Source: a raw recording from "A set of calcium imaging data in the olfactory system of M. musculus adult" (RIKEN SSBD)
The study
The authors use in vivo two-photon GCaMP imaging in adult mice to compare activity at several stages of the olfactory system during nasal airflow (natural breathing, artificial sniffing or continuous flow) and during odors at several dilutions.

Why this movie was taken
It is one trial of many, in a series with continuous and periodic airflow; it was not chosen for what it shows. Filmed are mitral/tufted cells of the olfactory bulb (dendrites in glomeruli, inferred) with GCaMP (variant not recorded; brighter when calcium rises). Odor: 'Hex' (hexanoic acid or hexanal) 1:100, with continuous airflow instead of sniff pulses; both are inferred from labels, and the odor itself may be pulsed. Odor times are not recorded; onset near 54 s is inferred from sampled trials of the series. Both panels show the same 509 x 24 µm strip, 0.66 µm per movie pixel. Top: fluorescence (gray, fixed contrast, gamma 0.8, lightly smoothed). Bottom: dF/F against the 47-52 s mean (4 µm blur, detector offset not subtracted): black no change, red +30%, yellow +80%, white +150% or more, blue -25%, cyan -50%. 207 frames, each the mean of 3 scans, 0.106 s apart, from 47.0 to 68.8 s of a 76 s recording. No motion or bleaching correction.

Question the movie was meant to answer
Does mitral/tufted cell calcium change around odor delivery under continuous airflow, and if so where, when and in which direction?

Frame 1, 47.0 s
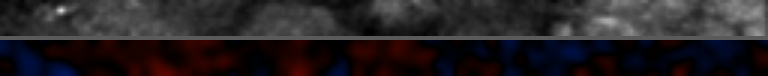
Mitral and tufted cells, the output neurons of the olfactory bulb, fill this strip, probably through their apical dendritic tufts. Each tuft branches inside a single glomerulus, where it receives glutamate from sensory axons that all express the same odorant receptor. Roughly rounded patches of brighter neuropil, one near the middle-left about 60 µm across, fit glomeruli cut by the thin strip, and the darker gaps between them are probably periglomerular tissue or vessels. GCaMP brightens as calcium enters through voltage-gated channels and NMDA receptors, so it reports excitation of the tufts. Local periglomerular and granule cells inhibit these neurons, so calcium can also fall below baseline where tonic firing is suppressed.

Sniffing normally packages odor into bursts, and in other work airflow pressure itself can excite sensory neurons. Continuous airflow removes that imposed rhythm, so the trial tests whether the odor alone, expected near 54 s, drives or suppresses particular glomeruli.

For now the tufts appear to be at rest. Calcium lies close to its own baseline, with faint, patchy rises in one half of the strip and faint dips in the other. No glomerulus stands out as a unit, so these are probably noise or small spontaneous fluctuations. Resting brightness differs between glomeruli, but that may reflect GCaMP expression or depth as much as activity.

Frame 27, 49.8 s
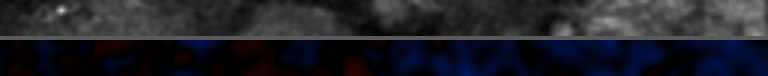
The mitral and tufted cell tufts stay at rest under continuous airflow, and no glomerulus holds a calcium change. Faint rises and dips swap places within about half a second, so the earlier split between the two halves of the strip was passing fluctuation, not a lasting difference between glomeruli. The weak dip now spread over much of one half crosses both bright neuropil and dim tissue, which fits noise or slight tissue movement better than inhibition of a particular glomerulus.

The small bright neuropil patch near the middle comes closest to acting as a unit: it sits almost 10% below baseline around 48.2-48.3 s, rises almost as far above it by 49.3-49.4 s, then fades back. This could be weak spontaneous bursting shared by tufts in one glomerulus, but a small shift at its sharp edge with the dark gap could look the same.

Airflow alone is therefore not visibly driving a strong or sustained response here before the expected odor.

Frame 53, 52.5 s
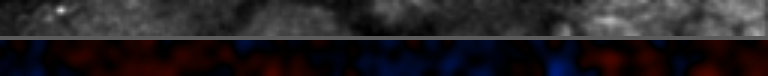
The mitral and tufted cells remain at rest under continuous airflow, with no glomerulus holding a rise or fall in calcium before the expected odor. The largest changes are weak dips near 49.9 and 52.1 s that reverse within a few tenths of a second. The second lowers the 60 µm glomerulus, the small patch, the dim tissue beside it and the bright neuropil at the far end by about 6-10%, while the opposite bright territory and the darkest gaps barely change. Lateral inhibition or a pause in tonic firing could cause so patchy a dip. A curved bright process at the brighter end of the strip also fades and returns with it, and although nothing visibly shifts sideways, a brief movement through the focal plane, perhaps with breathing or pulse, is equally possible.

Two places stay low more often. The small middle patch is mostly below baseline from about 51.1 s, which weakens the earlier idea of bursting there. A small rounded profile, perhaps a cell body or dendrite, dips repeatedly from about 50.1 s. Both border dark gaps, so slight displacement is as likely as reduced firing.

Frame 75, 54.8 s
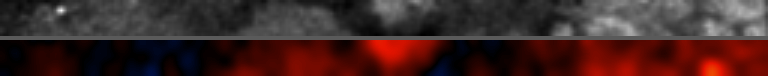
Mitral and tufted cells in particular glomeruli have probably begun to answer the odor. Through 54.7 s the tufts only flickered around baseline, including a short dip in the small middle patch near 53.7-53.9 s. By 54.8 s that patch has risen by about 25-30% as a unit, and the bright neuropil at the far end rises with it by about 15%, strongest in one small spot that could be a single dendrite or cell body. The 60 µm glomerulus rises almost as much, about 13%, while the opposite end and the dim tissue beside the patch stay near baseline.

This selectivity, with structures keeping their place, fits calcium entry better than the earlier tissue movement. Sensory axons whose receptors bind the odor probably release glutamate onto these tufts, and the resulting depolarization and spiking open calcium channels. The onset, within a single 0.1 s step, fits the inferred odor time, although a spontaneous burst is not yet excluded. The small patch now looks like part of a glomerulus.

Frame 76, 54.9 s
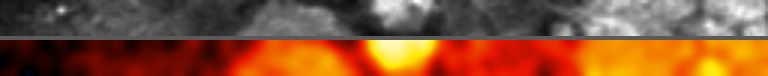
Mitral and tufted cells in several glomeruli are now firing strongly together, with calcium climbing steeply within a single 0.1 s step. The small middle patch responds most strongly, jumping from about 30% to more than 100% above baseline. The 60 µm glomerulus and the bright neuropil at the far end reach roughly 50-60% in the same step, so the patch is the largest responder, with no clear head start, while the opposite end barely rises. Structures brighten in place, so tissue movement cannot explain this, and a shared onset across separate glomeruli makes odor-driven input more likely than a local spontaneous burst.

The graded amplitudes probably reflect how well each glomerulus's receptor binds the odor, though baseline brightness also affects dF/F. Such a fast rise suits a synchronized burst; in other work, glutamate spillover and electrical coupling between tufts help recruit cells of one glomerulus together.

The dim tissue beyond the patch, near baseline at 54.8 s, has now risen about 30%, so the response is broader than it first looked. This may be sparse dendrites there, or out-of-focus light from active glomeruli.

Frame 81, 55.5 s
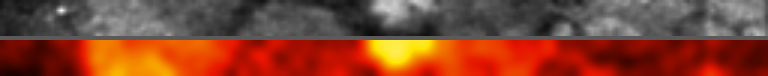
Tufts in two more glomeruli join the burst about 0.1 s after the first group, and then calcium falls at different rates across glomeruli. By about 55.0 s the dim neuropil beside the small patch jumps to roughly 80%, passing 100% a step later, while a second dim territory, quiet at 54.9 s, climbs to about 60%. The neuropil beyond it barely responds. Their sharp borders and separate timing correct the earlier reading of sparse dendrites or out-of-focus light: the dim tissue beside the patch is probably a glomerulus.

All then decline, with the far-end neuropil dropping from about 70% to near 15% by 55.5 s, the 60 µm glomerulus to about 20%, and the dim glomerulus from nearly 110% to 35%. The small patch peaks near or above 150% and stays near 90%. The second late territory dips only to about 45% and is already climbing again at 55.5 s, while the others still fall.

Such rapid falls suggest firing stopped abruptly and calcium was cleared, perhaps helped by periglomerular and granule cell inhibition. Differing receptor affinity probably contributes to the staggered onsets.

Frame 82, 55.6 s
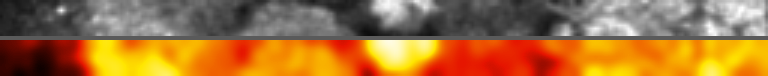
Mitral and tufted cells fire a second synchronized burst about 0.65 s after the first began, so the fall by 55.5 s was a pause, not the end of the response. Within one 0.1 s step, calcium in the far-end neuropil jumps from about 15% to 65-70% above baseline, the 60 µm glomerulus rises from about 20% to 60%, and the small patch climbs from 90% to about 120%. Structures brighten in place, which again excludes tissue movement.

The dim glomerulus beside the patch does not share the step and stays near 30-35%, either because it lags again, as in the first burst, or because its large first response has left it adapted or inhibited. The other late territory, which had started to climb a step earlier, rises to roughly 70%, while the neuropil beyond it stays near baseline.

Recurrence under continuous airflow suggests either pulsed odor or residual breathing movement packaging the input, or a bulbar rhythm: in other work, external tufted cells burst spontaneously and rhythmically in bulb slices [PMC5776129]. Two bursts cannot yet establish a rhythm.

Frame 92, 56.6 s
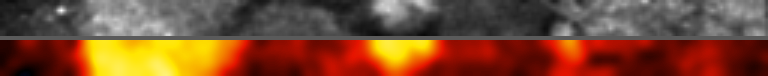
Mitral and tufted cells fire a third burst near 56.3 s, 0.6 s after the second peaked near 55.7 s, so the response now looks rhythmic at roughly 1.7 Hz. Between them calcium in the far-end neuropil falls to about 20%, rebounds to about 80%, then drops to near 15% by 56.6 s. The 60 µm glomerulus follows the same cycle, while the small patch swings between near 150% and about 80-90%, probably because new calcium enters before the last load is cleared.

The second late territory slips out of step. It peaked with the others near 55.8 s, but then peaks about 0.15 s before their third burst, sags to 70% as they fall, and is climbing past 80% when they reach their trough. Its tufts probably burst with a different delay, through different receptor input or inhibition, so it was not simply joining the leaders.

The glomerulus beside the patch peaks only near 35%, about 0.1 s after the leaders, so its strong first surge did not repeat: it probably adapts or is inhibited after the first burst.

Pulsed odor, residual breathing or intrinsic bursting could each set this pace.

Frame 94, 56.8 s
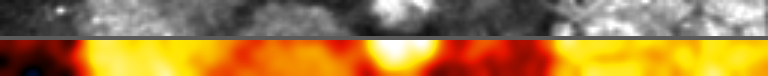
Mitral and tufted cells fire a fourth synchronized burst. Calcium in the far-end neuropil climbs from about 15% to 45% and then 75-80% above baseline over two 0.1 s steps, while the 60 µm glomerulus rises from about 15% to 40% and then nearly 60%. The bursts began their steep rises near 55.5, 56.2 and now 56.7 s, which keeps the rhythm close to one burst every 0.6 s.

The small patch barely rises at 56.7 s, when the far-end tufts are already climbing, then jumps toward 140-150%. It trails them by roughly 0.05 s, perhaps because of slower recruitment, or because residual calcium masks its first spikes.

The second late territory peaks near 98% at 56.7 s and recedes as the others keep rising, which supports a different phase. The glomerulus beside the patch rises only from about 16% to 26%, with a small delay, probably because it is inhibited or adapted. Differing phases argue against a movement artifact, but do not separate rhythmic input from intrinsic bursting.

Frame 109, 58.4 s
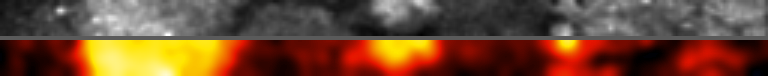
Mitral and tufted cells keep bursting, with two more full cycles peaking near 57.5 and 58.1 s. Calcium in the far-end neuropil falls to about 20% above baseline at 57.3 and 57.8 s, returns to about 75% each time, and almost reaches baseline by 58.4 s. The small patch swings between about 140% and 70-80%. The far-end peaks hold nearly constant, so recruitment there is not clearly weakening, whereas the 60 µm glomerulus has declined from about 75% in the second burst to below 60%, perhaps through receptor adaptation, synaptic depression or inhibition of its own input.

The second late territory clearly bursts out of phase. It stays above about 70% throughout and peaks near 57.4 and 57.9 s, as the others begin to rise, then is weakest just after their peaks. Its input or inhibition probably differs in timing, and tissue motion could hardly produce this mismatch.

The glomerulus beside the patch follows the shared cycle weakly, between about 10% and 30% and slightly late.

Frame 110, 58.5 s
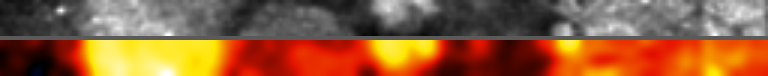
Mitral and tufted cells start another synchronized burst, so the near-baseline calcium at 58.4 s was again a pause between cycles and not the end of the response. Within one 0.1 s step the far-end neuropil climbs from about 10% to 40-50% above baseline, with small spots higher, and the 60 µm glomerulus rises from about 10% to 30%. This step is about as large as the one that opened the fourth burst, so the deeper trough probably reflects more complete silencing or clearance between bursts, with recruitment intact.

The small patch rises only from about 75% to 85%, as at the fourth burst's onset, so its short lag behind the far-end tufts may be repeatable. The second late territory is near its own peak, almost 100%, while the others are only starting, consistent with its shifted phase. The glomerulus beside the patch remains weak, about 10% with one brighter spot, although its active neighbours rise. Pulsed odor, breathing or intrinsic bursting could still set the pace.

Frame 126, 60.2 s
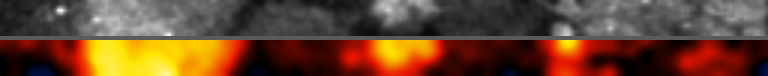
Mitral and tufted cells complete three more cycles and fall silent, or nearly so, between them. Calcium in the far-end neuropil peaks near 58.7, 59.3 and 59.9 s at a steady 70% or so above baseline, drops to about 10-15% in between, and to about 10% by 60.2 s. The 60 µm glomerulus cycles with it, its peaks shrinking slightly to about 45%.

The interval has stayed at 0.60 s to within about 0.01 s. That equals the sniff interval in this series' periodic trials, and a second continuous-airflow trial bursts at the same interval with its cycles shifted like its odor onset. A clocked odor pulse is therefore the likeliest pacemaker, and in other work mitral and tufted cells follow odor pulses from 2 to 20 Hz [PMC9145232]. Breathing or an intrinsic rhythm reset by the odor is not excluded.

The second late territory keeps its own phase, near 90% around the others' troughs and lowest, about 55-60%, 0.15 s after their peaks. This stable offset suggests shared input with glomerulus-specific delay or inhibition.

The small patch and a spot at the far-end neuropil's border stay near 70-75% even in troughs, probably through slower calcium clearance or continued firing.

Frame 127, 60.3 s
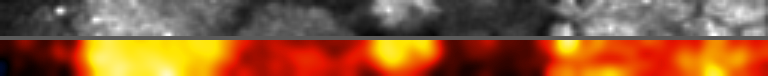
Mitral and tufted cells open another synchronized burst about 0.4 s after the 59.9 s peak, so their near-silence at 60.2 s was one more pause. Within one 0.1 s step the far-end neuropil rises from about 10% to 40-50% above baseline, and the 60 µm glomerulus from about 5% to nearly 30%. Even tufts that had returned to baseline join in, so recruitment across this neuropil is broad, probably through shared sensory input reinforced by coupling among tufts.

The small patch rises only from about 70% to 80%, as in the bursts opening at 56.7 and 58.5 s, which supports a repeatable short lag. The second late territory is near its own peak of about 90% as the others start, keeping its shifted phase.

The glomerulus beside the patch remains near 5-10% while the adjacent far-end neuropil brightens, so out-of-focus light contributes little there; weak drive, adaptation or inhibition is likelier.

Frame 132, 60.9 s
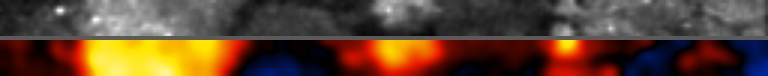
Mitral and tufted cells complete another burst, the tenth at 0.6 s spacing, and for the first time since odor onset some tufts fall below their resting calcium afterwards. The far-end neuropil and the 60 µm glomerulus peak near 60.5 s (about 70% and 50% above baseline). By 60.9 s the far-end neuropil is back at rest on average, and parts of it and of the 60 µm glomerulus sit roughly 10% below the pre-odor level. Inhibition between bursts, probably from periglomerular and granule cells, or a drop in sensory drive may now reduce tonic firing, although uncorrected bleaching could also lower the floor.

The small patch peaks about 0.05 s later, near 130-150%, confirming its short lag, then drops to about 65%. The glomerulus beside it rises weakly to about 25% at 60.6-60.7 s, roughly 0.1 s later than the far-end tufts, so it is still recruited with a delay.

The second late territory falls to about 50% at 60.7 s and recovers to 80-85% as the others go quiet. Its recovery rules out a field-wide dimming artifact.

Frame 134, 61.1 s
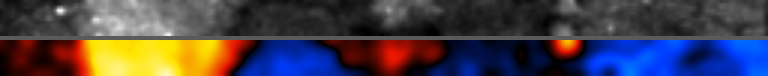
Mitral and tufted cells that had been bursting together now miss a beat and fall well below their resting calcium. Bursts had come every 0.6 s, so the next should have been rising from about 60.9 s and peaking near 61.1 s. Instead, within 0.2 s, the far-end neuropil drops from near baseline to roughly 20-25% below it, and the 60 µm glomerulus to about 20% below. So rapid and selective a fall rules out bleaching, raised in the last note, and structures stay in place. These tufts probably fire tonically at rest, and granule or periglomerular inhibition, or loss of sensory drive, has now silenced them.

The small patch falls from about 65% to 20%, its lowest since the response began, and the glomerulus beside it dips slightly below baseline. The second late territory still reaches a peak of about 85% at 61.0 s, though no burst in the others accompanies it. Its peaks are therefore more likely delayed answers, about 0.45 s after the others' bursts, than an early lead. Its activity could recruit lateral inhibition onto the others, but odor offset with a delayed response there is at least as likely.

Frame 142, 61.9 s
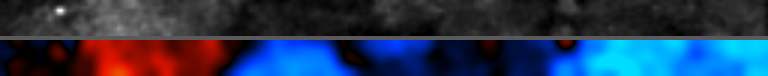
The odor response now appears to be ending: no burst has followed the one at 60.5 s, and calcium falls smoothly in every glomerulus that was still bursting. The second late territory, the last one strongly active, declines from about 85% above baseline to 20% by 61.9 s. It halves in roughly 0.5 s without its usual rebound, as expected if firing stopped and calcium is being cleared and released from GCaMP. The spot at the far-end neuropil's border, already falling since the last burst, decays from about 50% to baseline ahead of it.

Elsewhere suppression deepens. The far-end neuropil reaches 40-50% below rest, the 60 µm glomerulus about 35%, and the small patch crosses to about 20% below. The glomerulus beside the patch stays near baseline, so this is not uniform dimming. The tufts that burst most in phase are suppressed most, probably by lingering inhibition, afterhyperpolarization or reduced sensory drive. In other work, suppressed mitral and tufted calcium nearly always came with reduced glutamate input [PMC8059884], which favors lost drive.

Suppression grows as the late territory fades, which weakens the last note's idea that its activity was causing it, although inhibition can outlast its trigger. Odor offset is likely but unrecorded.

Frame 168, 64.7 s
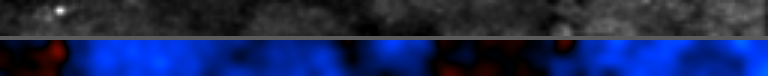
Mitral and tufted cells have stopped bursting, and the late territory now enters the suppression that its neighbours entered earlier. Its calcium falls from about 20% above rest to baseline by 62.3 s, then undershoots to roughly 15% below at 62.9 s and about 20% below from 63.7 s. Clearance alone would stop at rest, so its tonic firing has probably fallen too. This corrects the last note's link between suppression and bursting in phase: the out-of-phase glomerulus is suppressed as well, after its own firing ends.

Meanwhile the early responders recover slowly. The far-end neuropil climbs from 40-50% below rest to about 20% below by 64.2 s, and the 60 µm glomerulus from about 35% to 15-20% below by 64.7 s. The small patch stays near 20% below. Recovery beside fresh suppression argues against bleaching. Lingering inhibition, afterhyperpolarization or weakened sensory drive could each last seconds.

The glomerulus beside the patch and the neuropil beyond the late territory, both weak responders recently, stay near baseline, so suppression follows strong activity.

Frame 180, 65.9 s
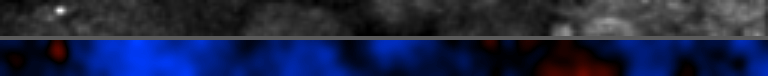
Mitral and tufted cells in the far-end neuropil are coming out of suppression, while the late territory stays silenced. After little progress since 64.2 s, calcium in the far-end neuropil climbs from about 20-25% below rest at 64.9 s to roughly 10-15% below by 65.5 s. Its inner border reaches slightly above rest at 65.9 s. This slow, uneven climb differs from the earlier bursts, so tonic firing is probably returning as inhibition or afterhyperpolarization wears off, or as sensory drive recovers. The curved process near that border also brightens; because it faded during the earlier movement, a small focal shift could contribute there.

The small patch and 60 µm glomerulus recover only partly, to about 10-15% below, while the late territory remains near 20% below. Its later end of firing may explain this delay, though glomeruli could also differ in inhibition. The glomerulus beside the patch only flickers around rest. The 0.6 s rhythm does not resume, as it was also absent before onset, which makes breathing that continues throughout an unlikely pacemaker and favors pulsed odor.

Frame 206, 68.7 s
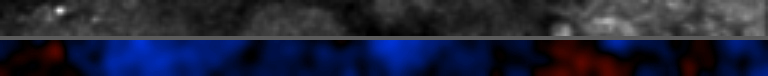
Mitral and tufted cells stay free of odor bursts, and tonic calcium returns unevenly toward rest. The far-end neuropil wavers between about 7% and 14% below rest until 67.1 s, dips to 15-18% below near 67.5 s, and regains that within 0.3 s, lying mostly within 5% of rest by 68.7 s. The last note's steady climb was therefore partly fluctuation. The curved process dims and brightens with it, so slight focal movement may contribute as well as fluctuating tonic firing.

The 60 µm glomerulus recovers to roughly 5-10% below rest, while the late territory, almost 15% below, and the small patch, 15-20% below, lag. This difference no longer follows simply from when firing ended, because the small patch fell silent before the late territory; local inhibition or intrinsic recovery probably differs between glomeruli.

The glomerulus beside the patch rises about 5% at 66.9 s and is slightly below rest by 67.3 s, no more than resting flicker. Suppression thus outlasts the bursting by several seconds.

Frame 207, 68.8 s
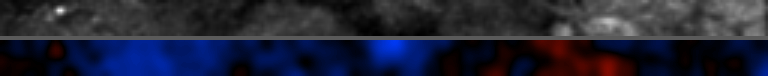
Mitral and tufted cells show no new event in this last 0.1 s. The glomerulus beside the small patch stays within about 5% of rest, no more than its usual flicker. The inner border of the far-end neuropil stays slightly above its pre-odor calcium, while the small patch remains about 15-20% below and the late territory about 12% below.

The suppression therefore survives to the end of the movie in some glomeruli, more than 6 s after the last strong activity, while neighbours are back at rest. Lasting local inhibition, slow afterhyperpolarization or reduced sensory drive could each hold tonic firing down. Slow bleaching may add a little to the deficit, but cannot explain its sudden onset or differences between glomeruli.

Under continuous airflow, these tufts thus answered near the expected odor time with ten glomerulus-specific bursts 0.6 s apart, in at least two phases, followed by suppression. The clock-like interval, confined to the response, points to pulsed odor, although the movie does not record the valve.

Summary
Mitral and tufted cells receive odor-specific sensory input in glomeruli, and local periglomerular and granule cells inhibit them. GCaMP in what are probably their dendritic tufts reports the balance of the two. Under continuous airflow the tufts stayed near rest until 54.7 s. From 54.8 s several glomeruli rose together, and two dimmer territories followed by about 0.1 s. The response then became rhythmic: the far-end neuropil, the 60 µm glomerulus and the small patch fired ten bursts 0.60 s apart, the last near 60.5 s, with the patch trailing by about 0.05 s. The dim glomerulus beside the patch surged to nearly 110% once, then followed at only 20-35%. The late territory stayed active throughout and, from the third burst, peaked about 0.45 s after the others. Around 61 s the in-phase tufts missed a beat and fell below resting calcium, the far-end neuropil and the 60 µm glomerulus reaching 35-50% below by 61.9 s. The late territory peaked once more at 61.0 s, then decayed and undershot as well. Recovery was slow and uneven, with the small patch and late territory still about 12-20% below rest at 68.8 s. Inhibition, afterhyperpolarization or lost sensory drive could cause this suppression.

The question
Yes: calcium changes in both directions, and the movie shows when and where. Most of the strip is at rest at 47.0 s. Activation begins at 54.8-54.9 s in the small patch, far-end neuropil and 60 µm glomerulus, then spreads to the two dim territories (55.5 s shows the uneven decay). The 58.5 s frame shows the late territory and small patch high while the neuropil beyond the late territory stays near baseline. The 61.1 s frame shows excitation and suppression side by side, and 68.8 s the lasting deficit. A second continuous-airflow trial repeats the order, rhythm and suppression, so direction and selectivity are reproducible. Attribution to odor is likely but not proven, because delivery times are inferred and there is no odor-free control. Glomerular borders and exact amplitudes are also uncertain, since the detector offset was not subtracted and the dF/F scale stops at +150% and -50%.

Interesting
1. Glomeruli burst every 0.60 s, constant to about 0.01 s, despite continuous airflow. This equals the sniff interval of the series' periodic trials. In those trials air alone modulates the tufts before odor; here no such rhythm appears before or after the response. The odor was therefore probably pulsed, and in other work mitral and tufted cells follow odor pulses at 2 Hz and above [PMC9145232]. Breathing, or an intrinsic rhythm reset by odor, is less likely but not excluded. Recording the odor valve, odor concentration and respiration would settle it.

2. The late territory's last peak comes 0.48 s after the last shared burst, with no burst beside it, so it probably answers each pulse late; a lead is less likely. Slower receptor input or early inhibition could cause the delay. The same last peak appears in the second trial. Imaging sensory axon calcium alongside, with and without GABA receptor block, would separate the two.

3. Suppression starts while the late territory is still active, and outlasts firing by over 6 s. I am fairly sure it is real at onset; slow bleaching or focal drift could add to the late deficit. In other work, suppressed mitral and tufted calcium nearly always came with reduced glutamate input [PMC8059884], which favors lost sensory drive. Glutamate imaging, with odor-free trials, would test this against inhibition and afterhyperpolarization. A small spot at the far-end neuropil's border decays slowly to rest without undershooting, here and in the second trial; it may be a tufted cell body or a piece of another glomerulus.

